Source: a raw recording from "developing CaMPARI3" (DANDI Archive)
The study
CaMPARI is a fluorescent calcium sensor that violet light converts permanently from green to red while calcium is high. Its fluorescence also dims reversibly when it binds calcium. To develop CaMPARI3, the authors expressed CaMPARI1 and candidate variants in mice with viral vectors and compared them by two-photon imaging of the living visual cortex.

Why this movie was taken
It is one of many recordings made for that comparison, here of CaMPARI1, delivered by local AAV injection, in primary visual cortex of a living P60 mouse (C5), 100 µm deep by the recording's name. Excitation 950 nm. The file does not say whether stimuli were shown, or whether this was before or after photoconversion. Left: fluorescence; active neurons should darken. Right: same area, dimming below each pixel's 85th percentile in this clip, in noise units, shown white. The clip covers 39.73 s in 150 frames (about 0.27 s apart), each averaging 8 raw frames, smoothed in time and space. The excerpt was placed to include the clearest local dip in the authors' traces, so it is not a random sample. Motion and bleaching are uncorrected; tissue movement, stray light, vessel shadows and noise mottle can also show on the right. Scale not recorded.

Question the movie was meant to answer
Does CaMPARI1 fluorescence change in individual cells during the recording, and if so where, when and for how long?

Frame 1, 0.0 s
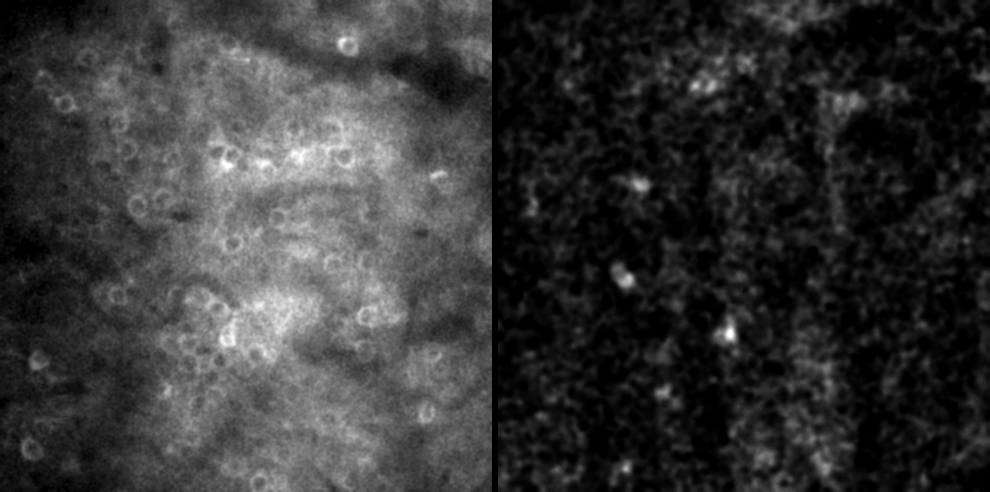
These are neurons in the upper cortex of a living mouse, at a depth usually near the layer 1/2 border, expressing CaMPARI1 from a local AAV. Many somata appear as bright rings around dark centres, as expected if the sensor fills the cytoplasm but is kept out of the nucleus. The haze between them probably comes from labelled dendrites and axons, and the dark bands are probably shadows of overlying vessels. When a neuron fires, calcium enters through voltage-gated channels and binds the sensor's calmodulin domain, dimming its fluorescence until calcium is pumped out again. At 950 nm, without violet light, this reversible dimming is the readout; permanent conversion is not being tested here.

At the start, most neurons sit near their own bright baseline, so most of the population shows no clear calcium rise. A few compact spots are already dimmed: one overlaps the brightest soma in the central-lower cluster, and a two-lobed one lies near ring-shaped cells to its left. They could be neurons with raised calcium, but a small tissue shift at a bright cell's edge would look similar. Recovery in place would favour calcium. The faint broad patches and vertical streak do not follow cell outlines, so they probably reflect stray light or movement.

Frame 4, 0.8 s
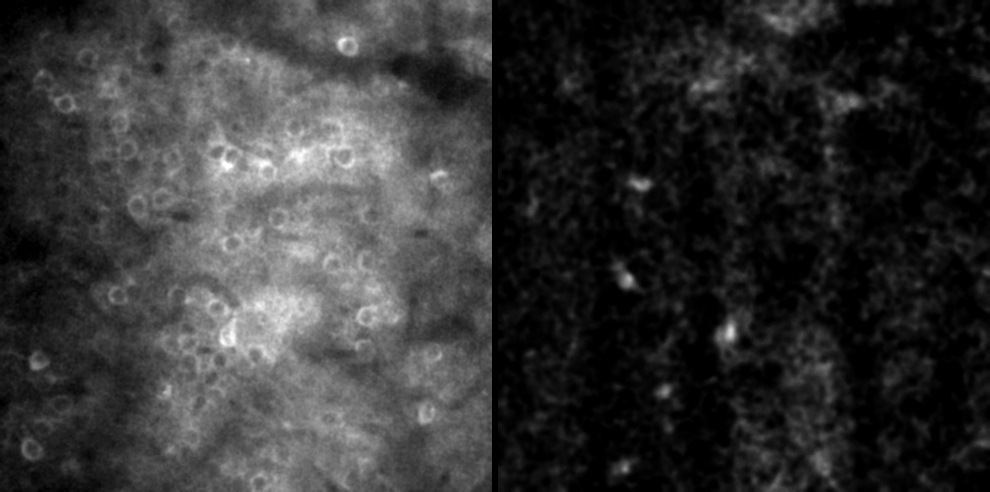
The same candidate neurons remain dimmed and have only begun to recover, so if calcium is responsible, it has stayed raised, or the sensor is still releasing it, for at least 0.8 s. Relative to nearby tissue, the larger lobe of the two-lobed site goes from about 15% to 13% below its baseline, the site above it from 10% to 9%, and the brightest soma from 7% to 6%. Both lobes fade in proportion. Slow recovery suits CaMPARI1, whose purified protein releases calcium at only 0.29 per second, a time constant near 3.4 s (PMC6202339). The mottle fades because the whole tissue brightens by about 1%, too little to explain the dimmed sites.

The two-lobed site lies beside a visible ring, over a faint body with a short process, so it probably marks a separate neuron's soma and proximal dendrite. If so, that body should brighten as calcium falls. The tissue shows no measurable sideways shift, so an edge displacement is a poor explanation. No new compact spot appears, so I see no sign of additional neurons becoming active.

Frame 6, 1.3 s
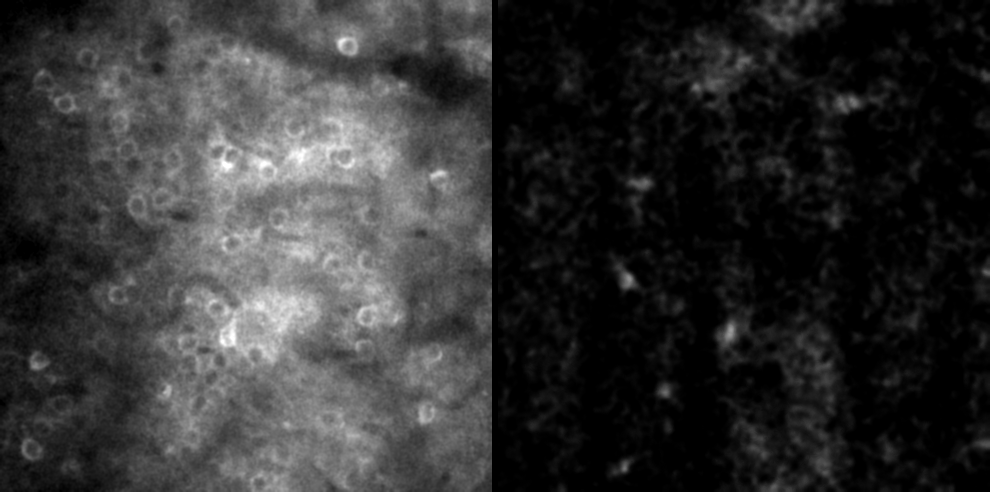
The candidate neurons continue toward baseline, as expected if calcium is being pumped out and CaMPARI1 is releasing it. From 0.8 to 1.3 s, dimming weakens in place on the brightest soma and more at the site above the two-lobed one, while the two-lobed site recovers only slightly, from about 13% to 12% below baseline. A further weak spot, on a small bright soma below and to the left of the brightest one, also persists. If these are calcium signals, different rates could reflect different spike loads or clearance, and all outlast a single brief spike.

The spots decline together, and the mottle fades as the whole tissue brightens slightly. Neurons and neuropil recovering from a common input would do this, and so would a shared optical change, though that alone would not dim these few sites several times more than their surroundings. At the two-lobed site a small body with a process is starting to show beside the ring, in the same place as the dimming. Neighbouring rings keep their positions, so tissue settling gains no support. The broad patches largely persist, still not following cells, and no other neuron clearly begins to dim.

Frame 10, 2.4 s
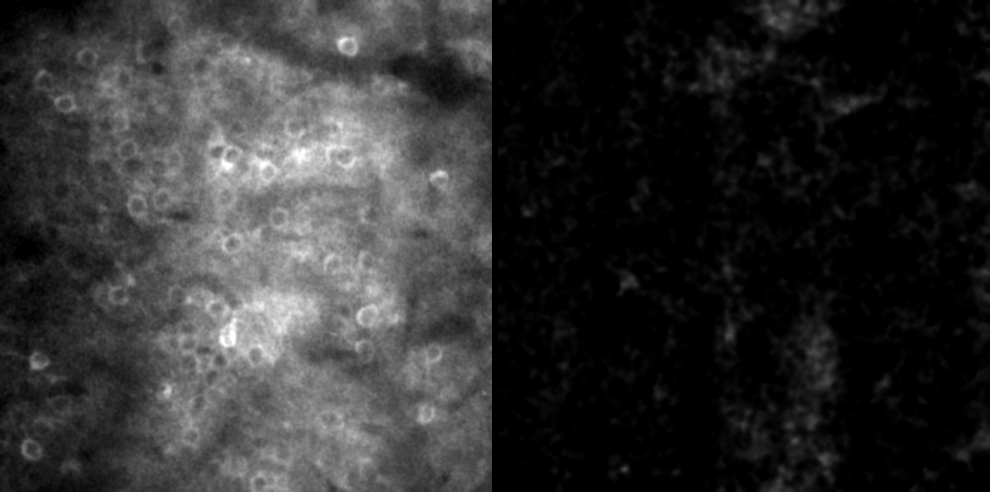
The candidate neurons recover at different rates. By 2.4 s the brightest soma and the small soma below and to its left are within about 3% of baseline relative to nearby tissue, and the site above the two-lobed one within 2%. The two-lobed neuron is only about half recovered, still 8% dim after starting at 15%. If this is calcium, a fall over 2 to 3 s fits the slow release of calcium by CaMPARI1 after a burst or run of spikes; the onset was missed and smoothing blurs the time course.

A neuron also emerges where the two-lobed dimming was. A bright, roughly triangular soma with a process brightens in place beside the ring, probably a pyramidal cell with its dendrite, so the two lobes mark one cell rather than the ring's edge. The ring itself keeps its position and shape, as do other somata; the bright cell near the right edge keeps nearly the same balance between its cap and its fainter rim. These observations favour calcium unbinding over tissue movement, although a very small change of depth cannot be excluded.

The broad patches persist without following cells. No new neuron clearly dims.

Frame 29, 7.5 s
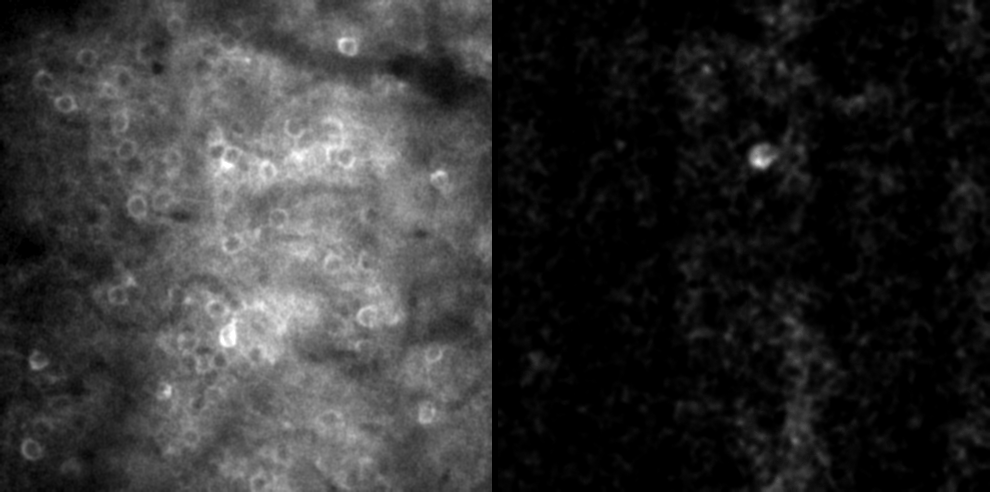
One neuron has begun a strong and isolated dimming, the best candidate so far for a real calcium rise. It lies in the bright upper cluster, where a bright patch hugs the top edge of a ring-shaped cell. Relative to nearby tissue it is about 2% dim at 4.8 s and 4 to 5% by 5.9 s, then deepens to 10% and fills out to a rounded soma-like shape by 7.5 s. The bright patch fades away while the ring beneath keeps its outline, brightness and place, so the signal probably belongs to a second soma overlapping that ring. A shift of the tissue would have altered the ring too, and neighbouring somata do not follow.

A build-up over about 3 s would fit repeated spiking, with calcium entering faster than it is pumped out, since blurring by smoothing is only about 1 s. The notch on one side might be a nucleus lacking sensor. Meanwhile the two-lobed neuron finishes its recovery by about 5 s, roughly exponentially with a time constant near 2.6 s, and the other early candidates stay near baseline. Whether the new one recovers in place is the next test.

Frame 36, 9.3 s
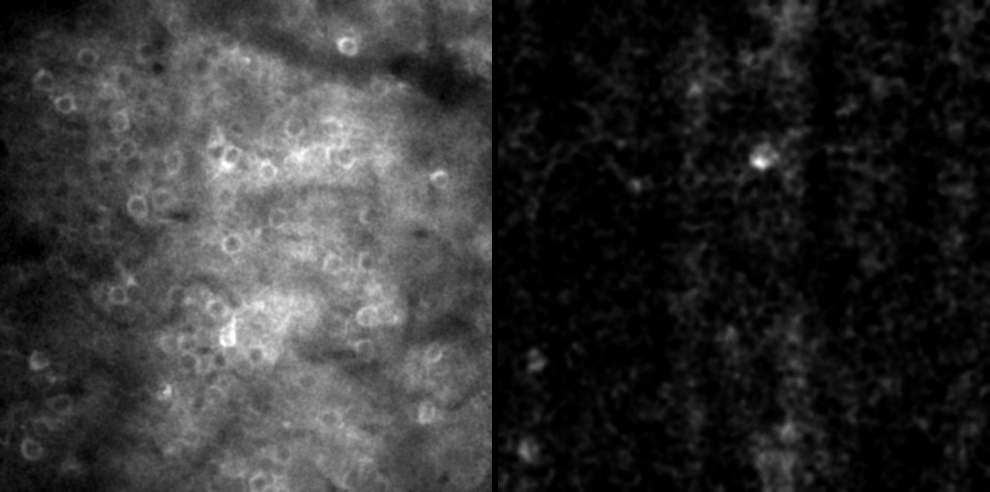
The candidate neuron in the upper cluster passes its deepest point at about 8.0 s and starts to recover, easing from 10% to 8% below nearby tissue by 9.3 s, 3.4 s after the dimming became clear. If this is calcium, entry roughly balanced removal until about 9 s, and removal is now winning. The dimmed area contracts at the same site while the ring below it stays put.

Two well-separated cells near the left edge also dim. The bright cap-like one falls gradually from about 7.7 s and is 8% dim by 8.5 s; the ring below it starts near 8.8 s and is already 10% dim by 9.3 s. Both signals cover visible somata and leave their outlines unchanged, as calcium rises should. The site left of the upper cluster, just above a ring, dims again to about 7% near 8.8 s and then eases. A soma-like bright patch visible there at 6 s has faded, so a neuron rather than empty tissue probably lies there. It is the same site that was dim at the start.

The whole tissue has also dimmed by about 2% since 6.4 s, from shared neuropil calcium or an optical change, and part of the weaker signals may follow it. The broad streaks still do not follow cells.

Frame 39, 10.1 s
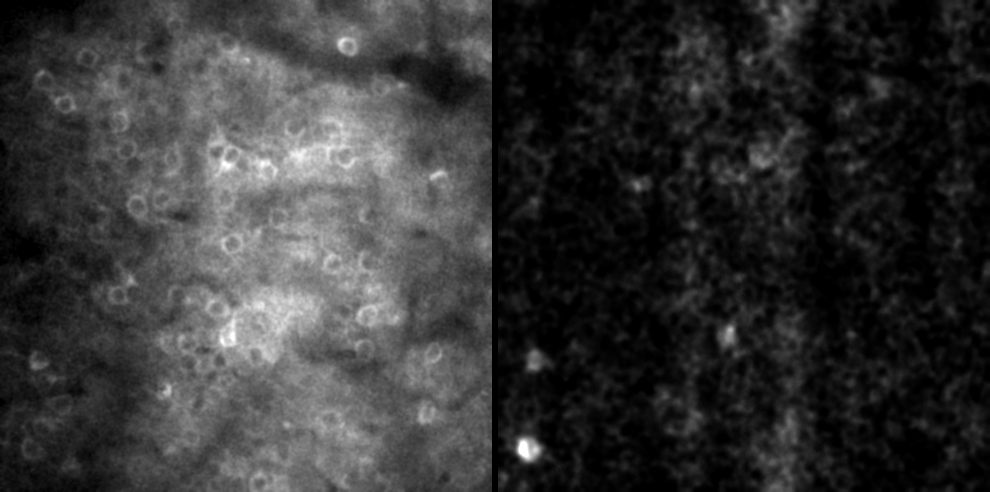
The upper-cluster neuron candidate returns most of the way to baseline in place, about 4 s after the dimming became clear: it goes from 8% to 3% below nearby tissue between 9.3 and 10.1 s, and the bright patch on the ring's top edge reappears. In-place recovery fits calcium being pumped out, but the last part is fast for CaMPARI1, whose purified protein releases calcium with a time constant near 3.4 s (PMC6202339). Release should be quicker at body temperature, but the timing is still awkward.

Meanwhile the ring-shaped neuron near the lower left edge dims steeply, from 10% to 22%, and its ring sinks toward the haze. The ring keeps its diameter and position as it fades, with the dimming deepest where the cytoplasm was brightest. That is what a calcium rise should do; a cell leaving focus would be expected to change size or blur. The cap-like cell above it is now about 11% dim.

The brightest soma also begins to dim again, by a few percent, without changing outline. It does so as the whole tissue falls 3 to 4%, so for this cell shared activity and a common optical change cannot be separated.

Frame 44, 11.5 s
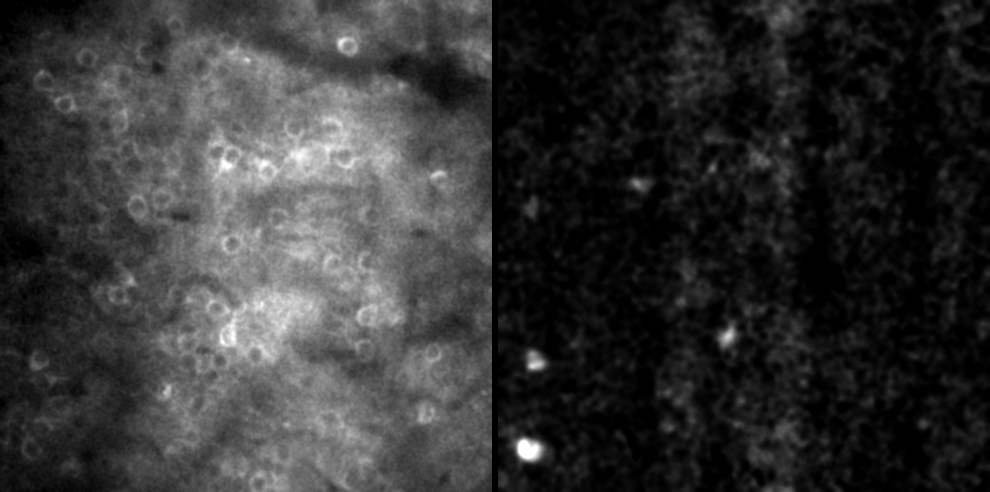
The ring-shaped neuron near the lower left edge reaches its deepest dimming, about 28% below nearby tissue, at 10.9 to 11.2 s and has just begun to ease by 11.5 s. Some 1.8 s separate the start of its fall from near-full depth, more than smoothing alone would give, so spiking was probably sustained for a second or more rather than a single brief event. The ring's contrast falls to less than half, yet its diameter and position are unchanged, so a focal shift is an unlikely cause. The cap-like cell above it dims more gradually, to about 16%, also in place, so the two neurons do not share one time course.

The mottle between cells fades slightly while these two signals hold or grow, so they do not simply follow the tissue as a whole. The brightest soma is dimmed by about 7%; it keeps its teardrop outline, and its drop coincides with the field-wide one, so its cause stays open.

The upper-cluster candidate is down to a weak residue. The site left of it, above the ring, is dim throughout, reaching about 9% near 10.9 s where a soma-like patch was visible earlier. That makes a faint neuron more likely, though this site too tracks the tissue as a whole.

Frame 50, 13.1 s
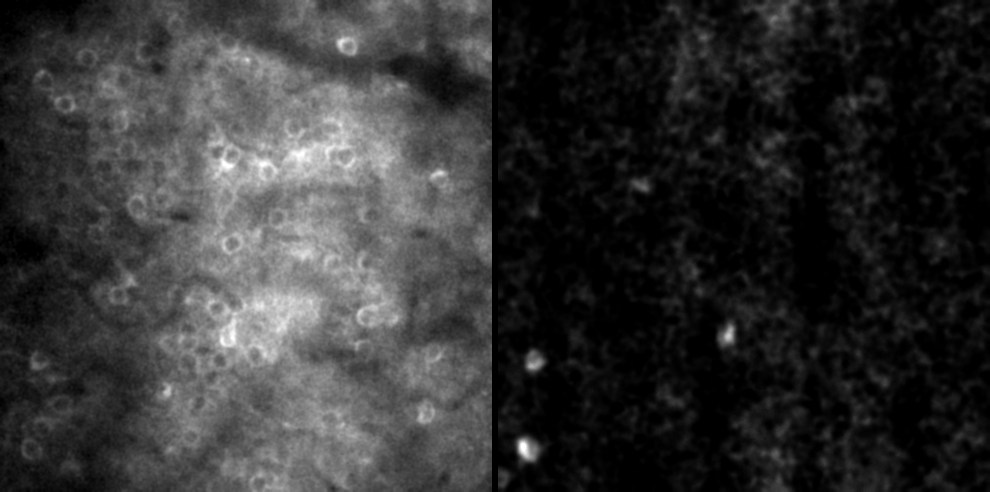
The ring-shaped neuron near the lower left edge is recovering slowly in place: its dimming eases from 26% to 19% below nearby tissue over this 1.6 s, and its ring stands out from the haze again with the same diameter. If this is calcium, spiking has probably slowed enough for removal to outpace entry. The recovery pauses near 12.3 to 12.8 s, which could be a little renewed firing, though smoothing and noise make that a guess. The cap-like neuron above it reaches its deepest point, about 17%, at 12.3 s, more than a second after its neighbour, and has begun to ease.

Nothing here asks for a focal explanation. Faint rings between these two neurons change little, and a ring near the lower right edge looks more like a tilted arc for a moment but keeps its place and most of its contrast. The right-edge cell's lower rim is a little fainter than before, a small change that noise or a slight depth shift could make.

The brightest soma stays about 6% dimmed, so it does not share the lower-left neuron's recovery. The site left of the upper cluster eases a little, and no new neuron clearly dims.

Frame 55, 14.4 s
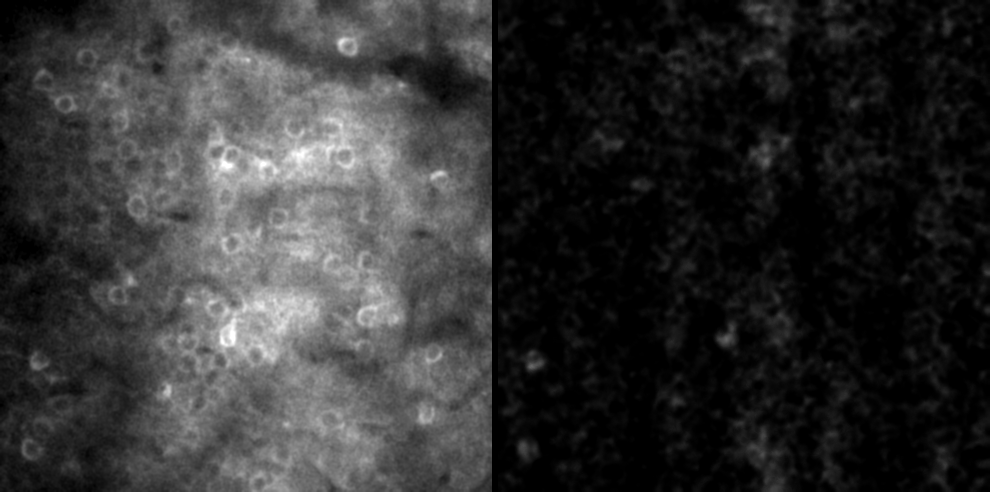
The ring-shaped neuron near the lower left edge has lost about two thirds of its dimming, easing to 12% below nearby tissue at 13.9 s and 8 to 9% at 14.4 s, while its ring stays in place. Its signal took about 2 s to deepen, stayed near its deepest for less than 2 s and is now fading with a time constant of roughly 2.4 s. A rise faster than the fall suits a run of spikes followed by calcium clearance and release from CaMPARI1, and the fall is close to the sensor's own unbinding time. This is the strongest and most calcium-like time course so far. The cap-like neuron above it has also recovered about half of its dimming, to 8%.

The brightest soma recovers too, to about 3%, without a change of outline. These signals decline as the whole tissue brightens by about 1% from 13.1 s, but the two left-edge cells change many times more than that, and other labelled somata hold steady, so a common shift of tissue or light cannot account for them. No new neuron convincingly dims.

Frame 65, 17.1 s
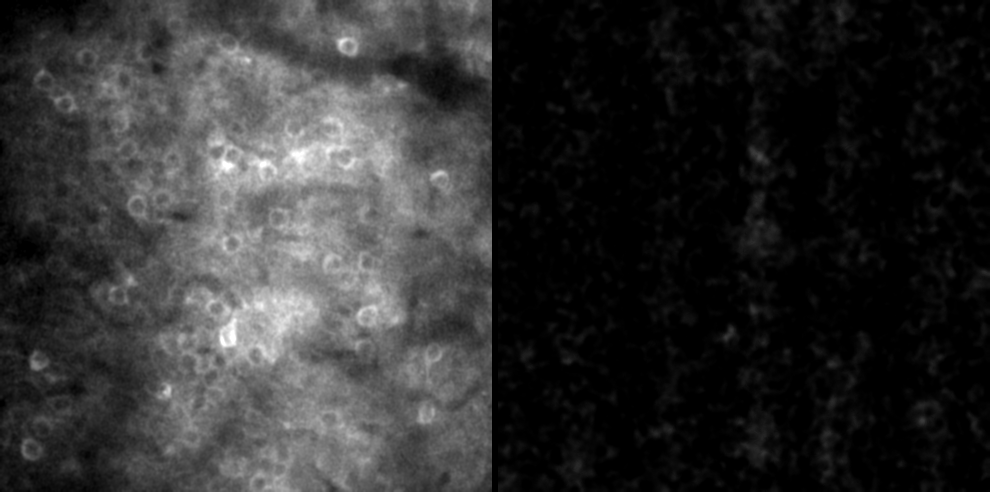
The neurons settle back toward baseline. The ring-shaped neuron near the lower left edge and the cap-like neuron above it recover slowly in place, from 4 to 5% below nearby tissue at 15.5 to 15.7 s to 2% or less by 17.1 s. If those were calcium signals, clearance and release from CaMPARI1 are now essentially complete, some 6 s after the lower-left neuron was deepest. Its tail fits the exponential unloading of a slow sensor.

The brightest soma keeps a weak dimming of about 4% through 15.2 s, which then falls to 2%. Its outline does not change as it recovers, and the right-edge cell shows no lasting change from cap to ring, so there is no good evidence for a focal shift. The soma's recovery does accompany a slow brightening of the whole tissue. The site left of the upper cluster also fades to a trace, as expected of a faint neuron returning to rest.

At 17.1 s a very faint ring of dimming appears around a soma near the lower right edge. It could be an early calcium rise or noise, and is too weak to call. The central vertical haze still ignores cell outlines.

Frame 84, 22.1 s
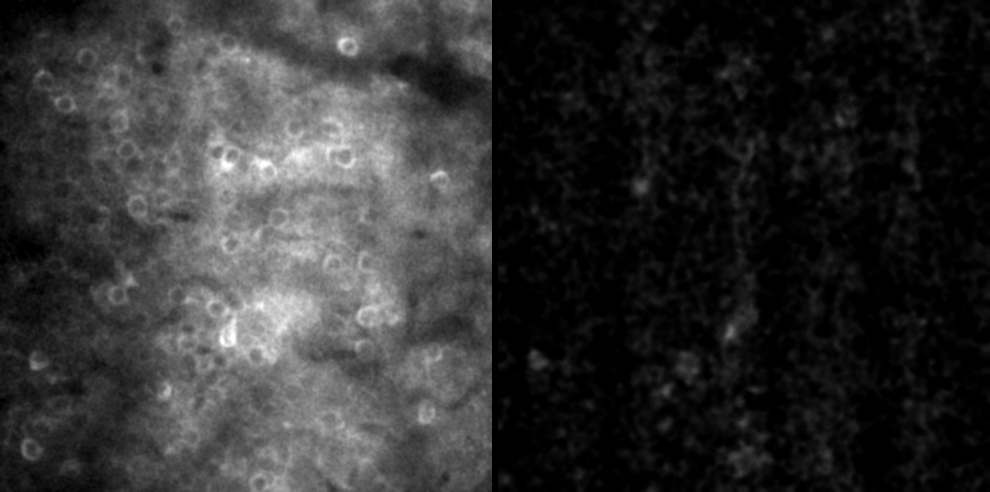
The neurons stay quiet for about 4 s, then several sites dim together between 21.3 and 22.1 s. The faint ring of dimming around the soma near the lower right edge is gone by 17.9 s, so it was not a lasting calcium rise.

At 22.1 s the cap-like neuron near the left edge and the site left of the upper cluster are each dimmed about 7% below nearby tissue; the brightest soma and the small soma below and to its left follow by about 3%. All are cells that dimmed before. The whole tissue falls by 2 to 3% at the same moment, in the same proportion from its darkest to its brightest regions. Shared input could do this, raising calcium in these neurons and in the labelled axons and dendrites around them; in mouse V1, neuropil activity is coherent over at least 200 µm (PMC5519560). A change in light or a very slight depth shift could also lower the whole field. Cell outlines and positions are unchanged, and these few neurons fall more than the field does, so I lean toward shared activity, with low confidence. The ring-shaped neuron near the lower left edge stays at baseline, so its earlier dimming was its own.

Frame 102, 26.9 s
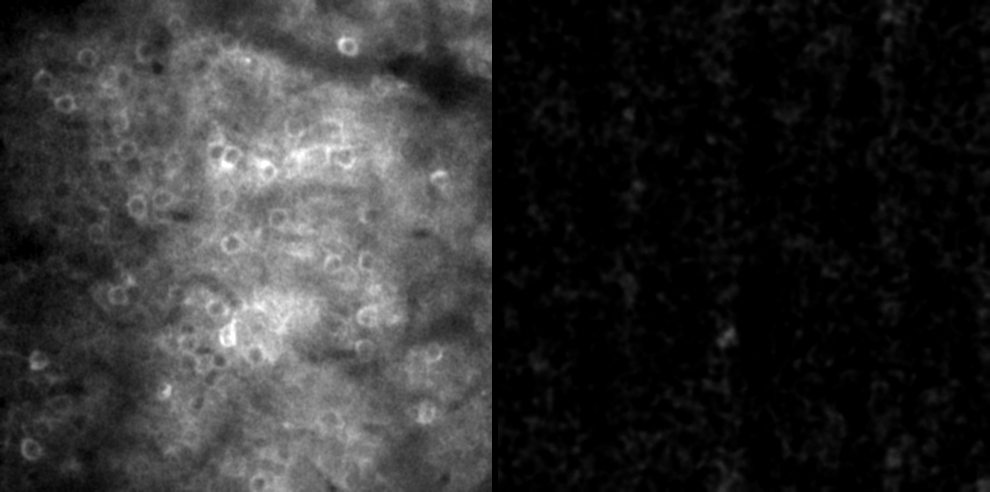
The dimmed neurons recover at different rates, so no single change explains them all equally well. Dimming peaks near 23 s: about 9% below nearby tissue in the cap-like neuron near the left edge and at the site left of the upper cluster, 5% in the small soma and 4% in the brightest one. The small soma is back near baseline by 24.8 s. The cap-like neuron stays about 8% dim to 24.8 s and still keeps 3 to 4% at 26.9 s, and the site left of the upper cluster fades from 5% at 24 s to under 3%. If these are calcium signals, the cap-like neuron probably kept firing for about 2 s before clearance took over, while the small soma received a briefer burst.

The tissue as a whole dips a second time near 26.1 s, and the brightest soma, which had eased to 3%, dims again to about 4% with it. Its outline and its dark nucleus stay the same, so it moves with the field rather than out of focus. Shared activity and a common optical change both remain possible for it. The lower-left ring-shaped neuron stays quiet apart from a 3% sag with that second dip.

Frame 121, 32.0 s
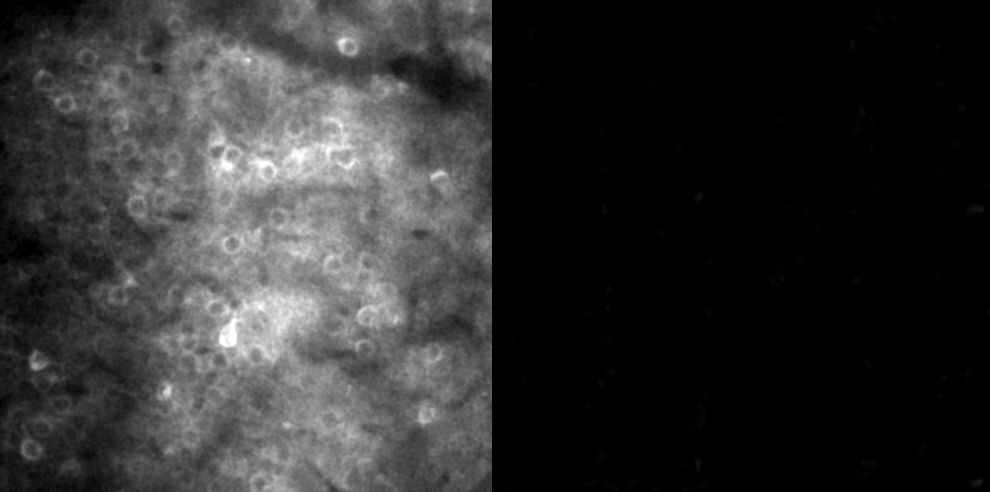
The neurons show no convincing calcium rise in this interval. The brightest soma loses its remaining dimming by about 28 s, and every earlier candidate then stays near or above baseline to 32.0 s. The cap-like neuron near the left edge climbs about 6% above its usual level relative to nearby tissue, so its resting calcium may be at its lowest here.

The brightest soma appears to change from a ring with a dark nucleus to a nearly filled shape, but its outline and process do not move. Its fluorescence simply rises past the top of the displayed range and hides the nucleus, so the filling reports brighter sensor rather than a new optical section or sensor entering the nucleus.

The whole tissue brightens by about 4% from 26.4 s and the mottle almost vanishes by 28.5 s. Bleaching would do the opposite; less calcium across the neuropil, or an optical change, could do this. Because most of the tissue now lies at or above its reference level, small calcium dips would be hidden, so this quiet argues against strong activity but not against weak firing.

